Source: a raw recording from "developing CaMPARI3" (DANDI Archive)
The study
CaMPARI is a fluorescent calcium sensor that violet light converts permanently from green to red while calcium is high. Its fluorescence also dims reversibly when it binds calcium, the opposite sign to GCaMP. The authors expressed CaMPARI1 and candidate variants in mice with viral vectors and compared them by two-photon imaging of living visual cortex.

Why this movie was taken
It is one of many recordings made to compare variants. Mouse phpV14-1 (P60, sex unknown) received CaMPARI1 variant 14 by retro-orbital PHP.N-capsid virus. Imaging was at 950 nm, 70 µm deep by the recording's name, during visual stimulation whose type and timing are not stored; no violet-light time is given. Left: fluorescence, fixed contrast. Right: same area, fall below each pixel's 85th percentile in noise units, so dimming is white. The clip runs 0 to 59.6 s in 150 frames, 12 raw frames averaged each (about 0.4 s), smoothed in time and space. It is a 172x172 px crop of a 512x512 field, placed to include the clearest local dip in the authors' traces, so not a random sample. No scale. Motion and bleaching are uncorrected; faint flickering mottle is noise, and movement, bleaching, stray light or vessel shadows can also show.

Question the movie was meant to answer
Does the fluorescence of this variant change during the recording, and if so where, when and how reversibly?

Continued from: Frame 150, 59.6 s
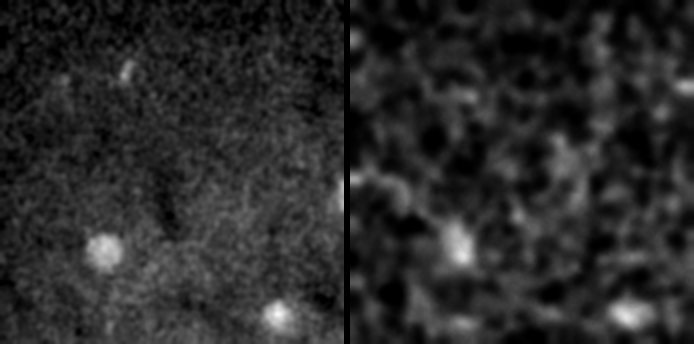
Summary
Calcium entering a firing neuron makes calmodulin in the variant bind its peptide, dimming the green chromophore. Pumps and exchangers then clear the calcium and the signal returns. For the first 22 s, two labelled somata in superficial visual cortex stayed near their bright level, apart from small dips near 1 and 15 s that both cells and the neuropil shared. From 22 to 25 s everything stepped down together, and this loss never fully reversed.

The soma beside the dark gap then lost about 9% of its signal from 38 s to a trough near 40 s, about twice as much as its neighbour and more than the shared change predicts. About two thirds returned by 44.8 s. This is the best calcium candidate, but the later part of its return was shared with the second soma and the neuropil, and the distant process also dimmed at the trough. From 47.6 s both somata dimmed together and about equally, lowest near 50.8, 53.2, 56.4 and 59.2 s with partial recoveries between. Neuropil dimming accompanied these losses, so movement or a field-wide change probably contributes.

At the end both somata are about 11% and the neuropil about 6% below their means over the first 24 s, so the reversible dips sit on a slow, stepwise decline.

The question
The movie answers this partly. Fluorescence does change. The soma beside the dark gap dims from 38 to 40 s and is mostly restored by 44.8 s. Both somata are clearly dimmed at 53.2 s, partly recover by 54.4 s, and are still dimmed at 59.6 s, so the last loss is not shown to reverse.

The brief dips are therefore mostly reversible, but the decline beneath them did not reverse within the clip. The movie cannot show that calcium caused any dip, since motion and bleaching are uncorrected and stimulus times are missing. In a deeper recording from the same mouse, one soma dims by about 14% and recovers within some 3 s while the neuropil around it changes by about 2%; no dip here is that clearly confined to one cell. Photoconversion was not tested, because no violet pulse or red channel is shown.

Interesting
1. The late joint losses recur about every 2.5 to 3 s, and weaker shared dips near 25, 28 and 33 s are irregularly but similarly spaced. They could reflect shared visual drive or slow network activity, but a tissue rhythm is also possible, though it would be slower than normal mouse breathing. Confidence in a biological rhythm is low, with only four strong dips. Stimulus, breathing and movement records, plus a calcium-insensitive fluorophore in the same cells, would separate these.

2. The slow decline is not smooth: the field holds its level for 22 s, then falls in steps near 22 to 25, 39 and 48 to 49 s. Bleaching under steady light should act from the start, so focus drift, more light-absorbing blood or a slow rise in resting calcium fit the timing better. The decline is fairly sure, its cause is not. Varying laser power, recording recovery in darkness and taking z-stacks would test it.

3. Both somata look filled, without a clear dark nucleus. If this variant carries a nuclear export signal, which the recording does not state, the plane may miss the nuclei, or heavily expressing cells may hold sensor there, where calcium changes more slowly. Confidence is low at this resolution. Z-stacks with a nuclear stain would tell.

